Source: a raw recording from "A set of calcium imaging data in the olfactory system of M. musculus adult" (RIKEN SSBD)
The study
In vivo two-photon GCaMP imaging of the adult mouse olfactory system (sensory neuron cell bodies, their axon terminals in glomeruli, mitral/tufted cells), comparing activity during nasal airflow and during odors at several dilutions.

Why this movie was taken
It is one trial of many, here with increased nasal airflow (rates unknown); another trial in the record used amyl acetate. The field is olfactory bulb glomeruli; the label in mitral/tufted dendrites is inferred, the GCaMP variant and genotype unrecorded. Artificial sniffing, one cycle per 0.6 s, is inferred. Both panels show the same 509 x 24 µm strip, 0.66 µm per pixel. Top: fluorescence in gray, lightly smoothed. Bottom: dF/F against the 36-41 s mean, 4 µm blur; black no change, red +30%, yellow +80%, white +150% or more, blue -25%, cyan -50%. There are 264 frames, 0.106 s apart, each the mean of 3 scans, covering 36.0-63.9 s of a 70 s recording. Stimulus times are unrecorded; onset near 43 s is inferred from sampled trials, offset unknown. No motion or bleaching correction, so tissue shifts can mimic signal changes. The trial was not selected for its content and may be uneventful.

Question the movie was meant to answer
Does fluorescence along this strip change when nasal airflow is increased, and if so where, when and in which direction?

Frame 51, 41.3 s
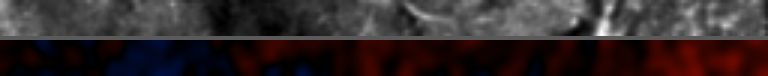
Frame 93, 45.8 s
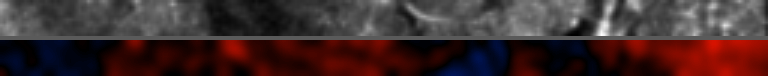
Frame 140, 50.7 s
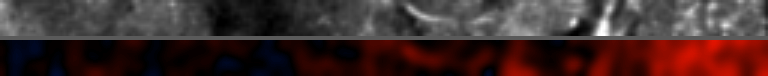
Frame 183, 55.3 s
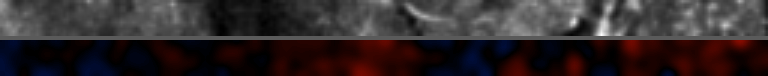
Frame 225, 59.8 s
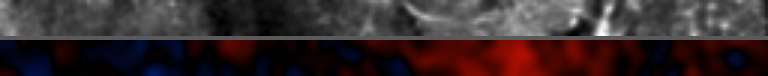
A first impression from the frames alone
The airflow response changes from a nearly unbroken plateau to deeply sniff-paced input. In the kymograph, the first roughly 1.5-2 s after 43.5 s stay high, with only shallow dips between 0.6 s cycles. From about 45.7 s each cycle falls much further, in places close to baseline, and the swing stays deep through the sag and the recovery to about 54.6 s. The notes describe lower peaks and a persistent swing, but not this loss of the tonic part at a fixed time. Inference: an early sustained drive (continuous sensory axon firing under stronger flow, or recurrent excitation and glutamate spillover within the glomerulus) adapts, leaving input tied to each sniff. Early calcium summation, indicator nonlinearity or a ramping airflow could give the same shape.

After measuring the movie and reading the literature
The first sniffs pulse as strongly as later ones
When airflow through a mouse's nose rises, a patch of its olfactory bulb pulses with every artificial sniff from the start; a raised level under the pulses fades smoothly over about two seconds, and the colour scale made the early pulses look shallow.

What cannot be tested comes first: there is one airflow trial, no pressure trace and no axon-terminal recording, so the cause of the decline stays inferred.

The first reader saw an unbroken plateau giving way, near 45.7 s, to deep sniff-locked dips, and inferred that continuous drive had adapted to leave pulsed input. The rise and the low late troughs are real. The shallow early cycles are not.

I converted the colours back to dF/F. In the right-hand patch fluorescence reaches 58% at 44.3 s but falls between sniffs, to 35, 31 and 17%. Measured below the line joining neighbouring peaks, the first three troughs are 19.6, 21.1 and 24.0 deep; only 2 of 14 later troughs exceed the early mean. The fitted swing is 22.8 early and 18.6 late, and a planted early weakening was detected at 8.7. The reader's own refutation criterion is met. The display explains the impression: from 62 to 34% red moves only from 245 to 232, whereas 35 to 11% takes it from 232 to 82. Frame averaging does not.

What changes is the level beneath the rhythm. Here it decays smoothly, time constant about 1.7 s, and a step fits far worse. The rhythm precedes the stimulus (12.2 points) and persists here in the odor trial without a comparable rise, so some of it is baseline airflow drive or axial movement.

Across two airflow and two odor patches in two trials, early swing is at least as large as late in 4 of 4. Two results qualify this. The middle odor patch has a shallow first trough, 16.4 against a later range of 17.2-21.6, and its mean falls sigmoidally. In the middle airflow patch the swing falls about twofold with the mean, against a rule that only the tonic part adapts.

Constant pulses through a linear calcium decay fail, so the effective drive must decline. Whether sniff pulses shrink or a tonic drive fades is undecided: the right patch fits both equally, two patches prefer shrinking pulses, one prefers fading tonic drive, and a mixture is lowest in three. Airflow stronger at first is not excluded.

The source is probably Iwata and colleagues 2017, unread. Tonic and phasic components under controlled airflow with odor are published (PMC3398873), as is adaptation over repeated inhalations (PMC8059884). In this patch, the claimed transition is largely a colour-scale effect over an ordinary decline of an onset response.

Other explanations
1. Adapting tonic drive plus constant sniff pulses: not resolved. BIC for adapting pulses v constant pulses plus adapting tonic: right 450 v 448 (both 446); middle airflow 154 v 206 (both 150); odor left 514 v 529 (both 519); odor middle 587 v 569 (both 559). Clear preference for the tonic version over pulses in 1 of 4 patches, the reverse in 2 of 4; the combined model is lowest in 3 of 4, so a tonic component is not excluded. About 30%.
2. Linear calcium summation of constant pulses: rejected alone (rms 7.67 v 2.85-3.02 right; 12.53 v 3.35-3.36 odor left).
3. Airflow or sniff pressure stronger or more continuous at first: untestable without a pressure trace; about 20%.
4. Indicator nonlinearity: early swing is not compressed, so not needed; an expansive nonlinearity could enlarge early swing and is not excluded.
5. Motion: in-plane shift below 0.25 native px in the main movie, weakly correlated with brightness before onset (y 0.34, x -0.12). In the odor movie shifts reach about 0.4 px. Axial motion could supply part of the constant rhythm; it does not readily explain a localized onset rise.

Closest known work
Nearest opened: PMC3398873 (Esclassan 2012; passages): rat bulb voltage-dye imaging with simulated airflow; odor responses have a tonic component with a superimposed phasic sniff-locked one, tonic depending on flow rate. Same two-component form; differs in odor, species, signal. Left as new: only the time constant in one airflow trial.
PMC8059884 (passages): glutamate and mitral/tufted calcium over repeated inhalation; adapting responses commonest, some tonic. Same adaptation; odors, not airflow.
PMC4585128 (passages): glomerular habituation after a 30 s odor, ascribed to receptor neurons; slower and odor-driven.
PMC3027679 (passages): airflow-locked mitral/tufted firing in rat; onset decay not seen in the passages read.
PMC13116878 (passages): airflow contributes to basal glomerular activity.
PMC12506969 (passages): airflow discrimination through bulb interneurons.
PMC6597857 (passages): single-inhalation dynamics, designed to minimise adaptation.
PMC6596515 (Wu 2017, airflow patterns in the bulb): not in the open collection, not read.

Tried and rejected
Fixed-time step in the cycle mean of the right patch: worse than an exponential, and a sigmoid adds nothing there. Constant linear pulses: rejected. In-plane motion: too small. 3-scan averaging: 95.5% transmission, simulated. Saturation of decoded dF/F: none in the main movie. Window choice: early swing stays 22.1-24.2. Gray panel, a second rendering of the same raw data: 55, 43, 40 in the first cycle windows, 28-39 later until the response ends. Separating tonic drive from adapting pulses: not resolved.

